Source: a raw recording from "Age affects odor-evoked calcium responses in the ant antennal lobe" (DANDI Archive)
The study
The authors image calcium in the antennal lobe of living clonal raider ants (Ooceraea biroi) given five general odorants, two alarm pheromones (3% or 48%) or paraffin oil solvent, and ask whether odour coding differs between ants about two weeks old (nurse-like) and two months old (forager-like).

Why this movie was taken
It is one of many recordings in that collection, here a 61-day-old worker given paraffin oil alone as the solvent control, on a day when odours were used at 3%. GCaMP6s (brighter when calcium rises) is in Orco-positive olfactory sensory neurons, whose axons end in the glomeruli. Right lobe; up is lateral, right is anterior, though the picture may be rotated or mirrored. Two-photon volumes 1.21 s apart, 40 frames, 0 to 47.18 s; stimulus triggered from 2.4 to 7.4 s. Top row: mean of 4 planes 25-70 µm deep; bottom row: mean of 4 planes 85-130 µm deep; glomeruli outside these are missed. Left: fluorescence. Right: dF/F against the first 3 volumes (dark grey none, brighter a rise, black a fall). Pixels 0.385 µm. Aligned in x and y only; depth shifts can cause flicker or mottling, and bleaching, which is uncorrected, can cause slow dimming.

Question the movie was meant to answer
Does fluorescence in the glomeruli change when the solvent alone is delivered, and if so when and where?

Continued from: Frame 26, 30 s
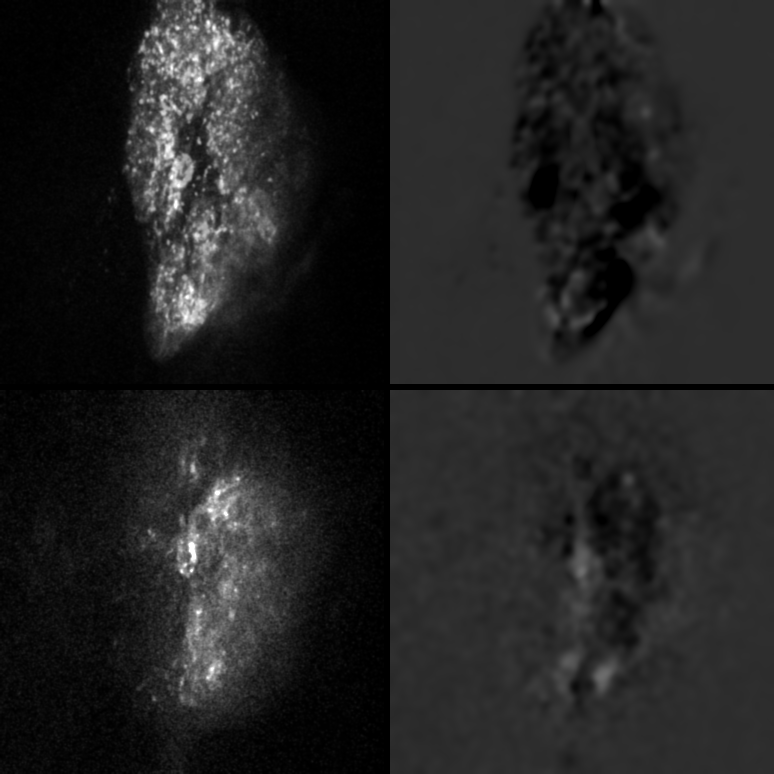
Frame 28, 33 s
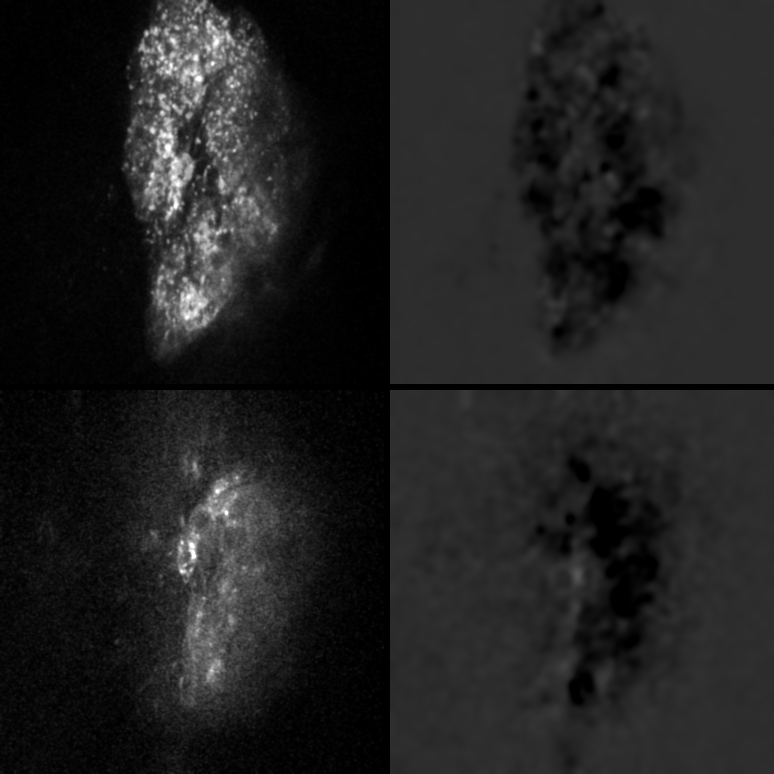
The antennal lobe has moved again, and more than 25 s after delivery ended its sensory axons still show no solvent response. The deep terminals darken in two steps, first laterally and then across most of the anterior half, while the rounded medial focus survives at 31 s but is lost by 33 s. The focus midway along the posterior border opens into a ring, then thins to a faint strip, as a changing cut through a bright-rimmed profile would.

In the shallow neuropil, the posterior patch has largely recovered, its deficit more than halving to about 16%. Recovery there alone would have favoured relief from suppressed firing, but the medial-anterior margin partly recovers too, while new loss spreads elsewhere, so shared displacement fits better. Beside the cleft, a ring-shaped unit looks a little more filled at 31 s and opens again by 33 s. If its axons end in an outer shell, the planes have probably moved briefly away from its centre; it does not brighten overall, which argues against calcium entry.

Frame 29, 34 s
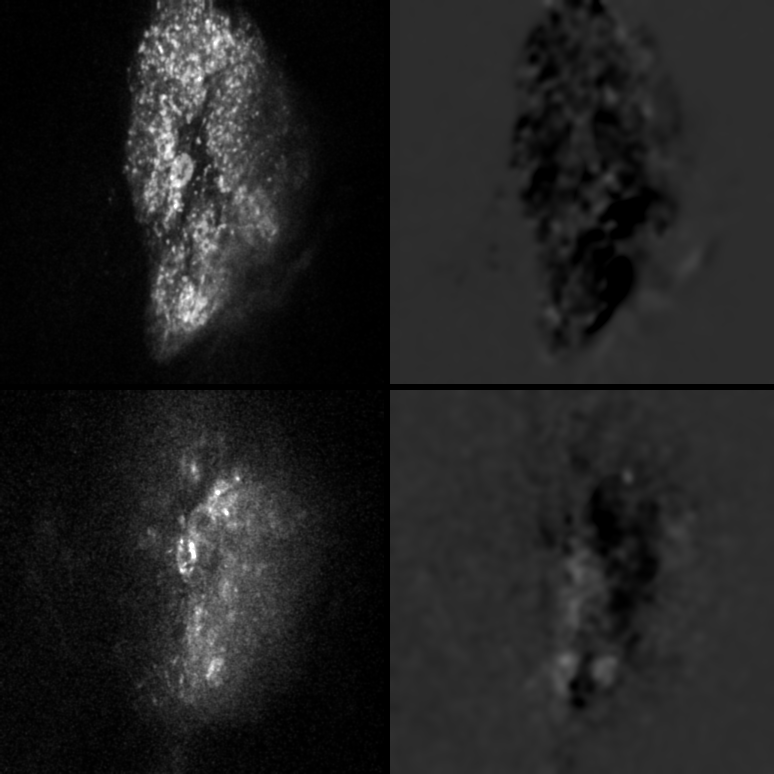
The antennal lobe swings back toward its position of about 30 s, and more than 26 s after delivery ended its sensory axons still show no solvent response. Within one volume the deep terminals recover part of their anterior and lateral loss, the posterior half brightens diffusely, and the two medial foci reappear on either side of the same dark strip. Two glomeruli could fire together again, but the broad recovery around them and the unchanged dark strip between them fit a recurring tissue position better; the shallow texture also matches that at 30 s more closely than that at 33 s.

The shallow neuropil changes the opposite way, as at 24 s: loss deepens into a sharp band along the medial-anterior margin, with faint brightening just outside it, as expected if that border were displaced. Beside the cleft, the ring-shaped unit shows a clear dark centre, much as at 30 s, so the planes again cut near its middle. Such reversible changes of profile support the depth-shift reading, with calcium neither needed nor clearly evident.

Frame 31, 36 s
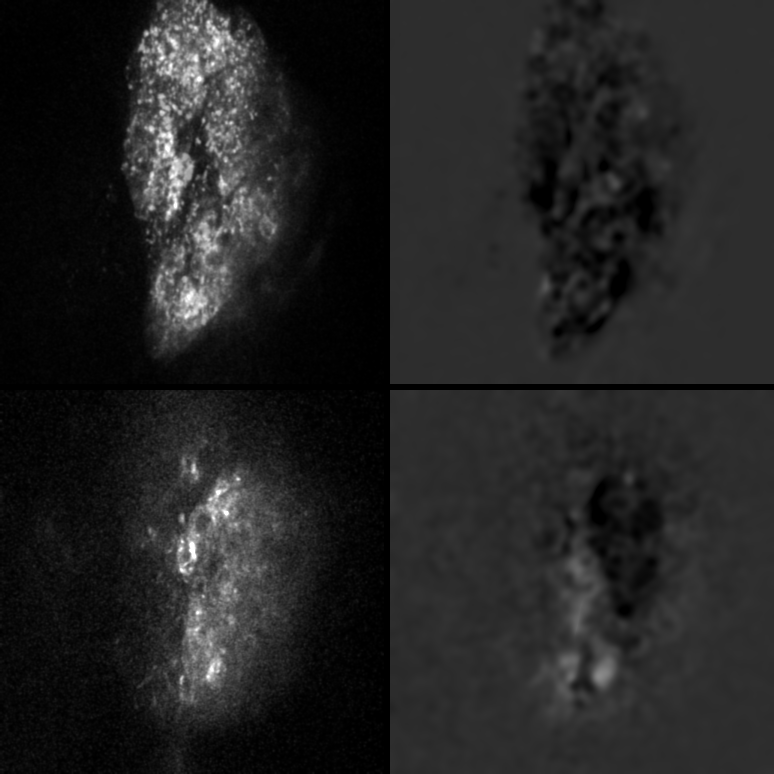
The antennal lobe keeps shifting, and nearly 29 s after delivery ended its sensory axons show no solvent response. Among the deep terminals, the two medial foci fade at 35 s as the dark strip between them widens, then return by 36 s, with the rounded one now brighter than at 34 s. A spontaneous burst in that glomerulus could add to it, but its partner and the strip change in the same steps, so movement of a bright terminal through the imaged depth remains likelier. The anterior deep loss persists throughout.

In the shallow neuropil, loss wraps around the medial tip at 35 s, then breaks by 36 s into fine light and dark arcs, as offset glomerular outlines would. The medial parts of both depths thus dim and recover together here, so the opposite changes I noted at 24 and 34 s are not a fixed rule, and the deformation is more complex than a simple tilt. The original posterior patch, largely recovered at 33 s, is dark again without any new delivery, further weakening solvent-driven suppression.

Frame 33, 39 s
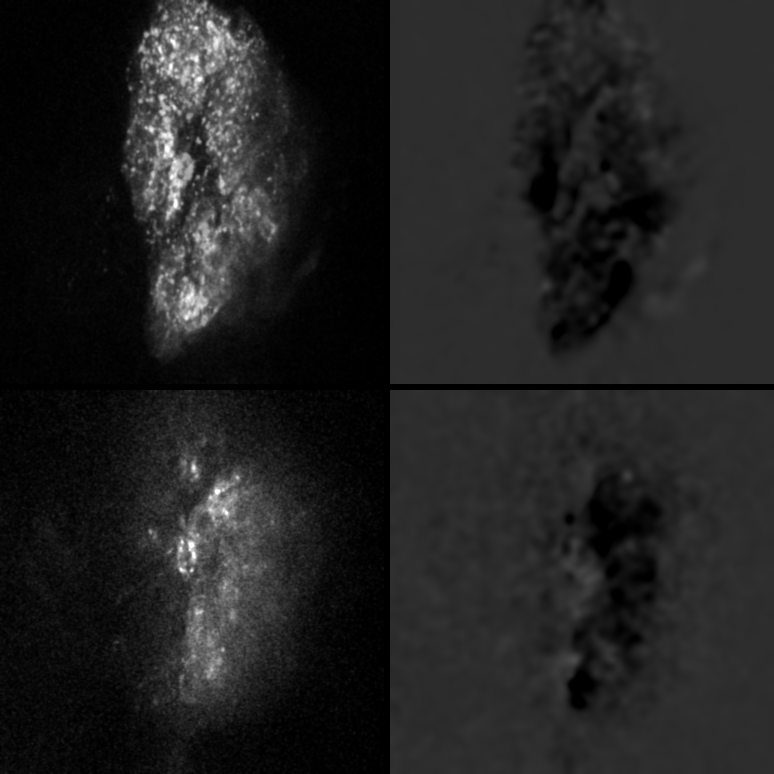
The deep sensory terminals dim together once more, about 31 s after delivery ended, and no glomerulus reports a solvent response. The two medial foci are still present at 38 s, the rounded one at about half its 36 s strength, then both are nearly lost by 39 s, as strong darkening appears at the medial-posterior border and the anterior loss spreads medially. Spontaneous firing that stopped could dim the foci, but would not drive the adjoining tissue below baseline. The bright ring-shaped profile on the posterior border and the small lateral clusters stay distinct throughout, so the axons have not all been silenced and a depth shift again fits best.

In the shallow neuropil, the fine arcs merge into compact losses in the original posterior patch, the anterior border and the medial-anterior margin. A faint strand outside that margin brightens slightly, probably tissue beyond the glomeruli moving into the imaged depth, which supports displacement over suppressed firing.

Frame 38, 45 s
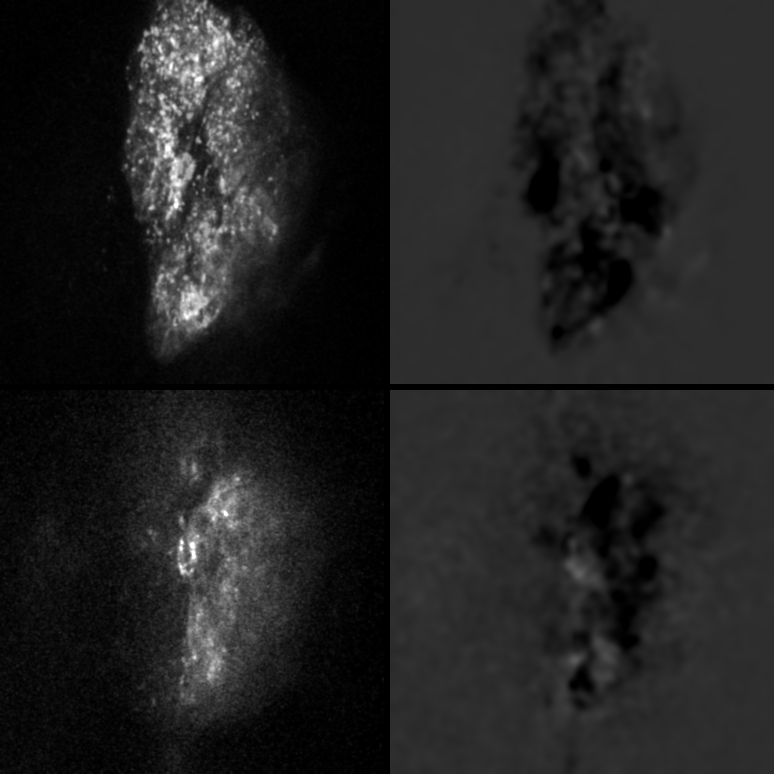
The antennal lobe keeps rocking through the imaged depth, and more than 37 s after delivery ended its sensory axons still show no solvent response. Among the deep terminals, the rounded medial focus returns by 41 s, weakens at 42 s as the medial-posterior border darkens, then reappears at 44 s as a bright arc around a dark centre. The patch midway along the posterior border, beside the ring-shaped profile, rises and falls in the same steps. Two glomeruli bursting together could look similar, and GCaMP6s may be fast enough to follow, but a filling terminal field should not turn into an arc, which fits a changing cut through a bright-rimmed glomerulus.

The most lateral small cluster falls to about 20% below baseline at 41 s, recovers, then falls as far again at 45 s, more like a structure slipping out of the imaged depth than calcium being cleared. The anterior deep loss persists.

In the shallow neuropil, the posterior and anterior patches stay dark and the medial-anterior margin sharpens into a band with faint brightening just outside it, again as a displaced border would. Bleaching may deepen these losses but cannot explain their shape.

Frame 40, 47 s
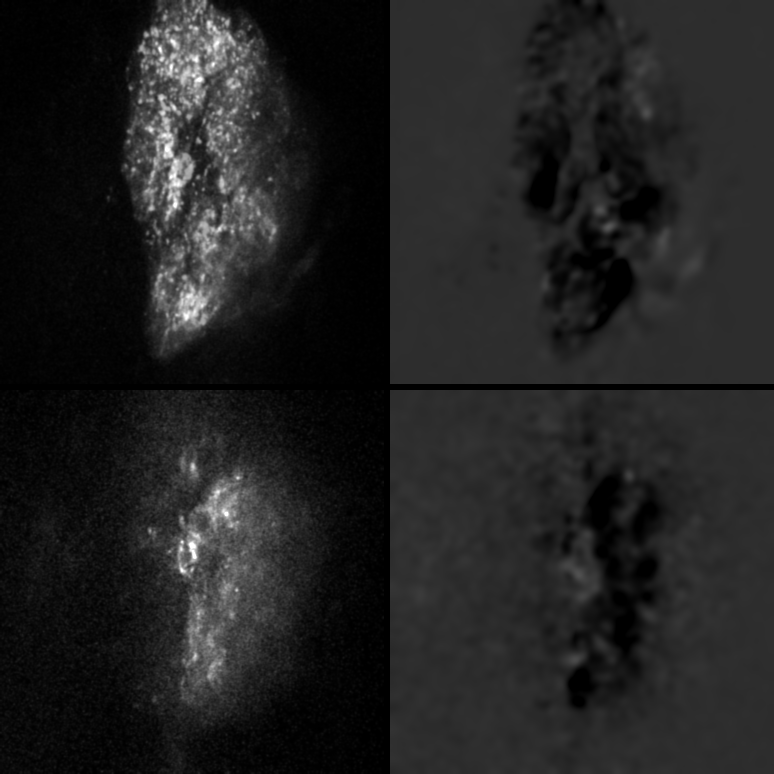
The recording ends almost 40 s after delivery with the antennal lobe still moving and no glomerulus showing a convincing solvent response. Among the deep terminals, the rounded medial focus is already lost at 46 s, its partner fades more slowly, and the dark patch at the medial-posterior border becomes compact. The most lateral cluster instead recovers about half its loss within one volume. Separate firing changes could do this, but the shallow medial-anterior loss also shrinks and then widens again, with faint brightening outside it, and small spots brighten by some 20% within the shallow neuropil between dark patches, so continuing deformation fits better.

Across the movie, no rise began with the pulse, filled a glomerulus and outlasted it. Bright foci flickered, often beside matching losses, and movement preceded the trigger. I therefore detect no calcium signal attributable to paraffin oil in the sampled axons of this ant. Weak or brief responses hidden by movement, or in unsampled glomeruli, remain possible, and so does suppressed firing in the shallow posterior patch, which dimmed from about 6 s. The lasting losses probably combine displacement with bleaching.

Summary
In this ant, Orco-positive sensory neurons carry odour information from the antenna to glomeruli in the right antennal lobe. In insects generally, axons sharing a receptor converge on one glomerulus, so an effective odour should raise terminal calcium, and thus GCaMP6s fluorescence, in particular glomeruli. Here the unstimulated axons outlined granular neuropil at 0 s, and the lobe was already moving before the trigger at 2.4 s: the largest change in shallow texture of the whole recording came between 0 and 1 s.

During delivery, a deep focus about 5 µm across at the medial end of the posterior border brightened by about 70% at 6 s, but had nearly gone at 7 s and reappeared at 11-12 s. The deep terminals dimmed broadly at 7, 13, 21, 33 and 39 s in similar spatial patterns, with partial recoveries between, as at 24 and 34 s. Tissue moving in depth probably explains these shared, reversible steps, several of which carried foci below baseline. A glomerulus-sized patch on the shallow posterior border dimmed from about 6 s, reached about 40% below baseline by 21 s, largely recovered at 33 s and darkened again. It, the anterior deep neuropil and the shallow medial-anterior margin were still dark at 47 s, probably from displacement plus some bleaching.

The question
I saw no convincing solvent response in any sampled glomerulus. None brightened with the pulse, stayed bright and then decayed. The best candidate, at 6 s, covered only an edge spot, nearly vanished within one volume while delivery continued, and recurred without delivery. GCaMP6s can decay fast enough (half-decay 0.4 to 1.8 s in mouse cortex, PMC4177405) that a brief burst is not excluded. The clearest lasting change that began during delivery was a loss, in the shallow posterior patch; suppressed firing is possible, but its partial recovery alongside the medial-anterior margin at 33 s favours movement. Later foci, such as the medial pair at 34 s, appeared more than 26 s after delivery and came and went with neighbouring losses. Fluorescence therefore changed, but not in a pattern clearly tied to the solvent.

For comparison, in an 18-day-old ant given 48% alarm pheromone, one deep glomerulus began to brighten at about 7 s, roughly doubled and took over 20 s to fade. Nothing like that happened here, while two other ants given paraffin oil showed flickering foci too. The movie answers the question partly: it argues against a strong, sustained rise, but movement could hide a weak or brief one, and some glomeruli were not sampled. The key frames are 0, 1, 6, 7, 33, 34 and 47 s.

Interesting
First, some glomeruli look like bright-rimmed rings, notably beside the shallow cleft at 30 and 34 s. Sensory axons may end mainly in an outer shell, as one class does in honeybees (PMC4148592), leaving the core to other neurites. I am moderately confident in the rings, less in the cause. Co-labelling axons, synapses and projection neurons would test it.

Second, the lobe moves recurrently and irregularly, beginning before delivery. Muscle contraction or haemolymph pumping could drive this. I am fairly confident of movement but unsure of its source. In mice, depth shifts of a few micrometres are enough to make small structures such as synapses fluctuate in two-photon recordings (PMC7318612). Faster volumetric imaging with a calcium-insensitive reference fluorophore, alongside video of the ant, would help.

Third, the rounded medial focus returned repeatedly, including at 24, 36 and 41 s. Spontaneous bursts in one receptor class could do this, but I think it less likely because neighbouring tissue changed too. Imaging with that reference, before and after removing antennal input, would separate firing from movement.

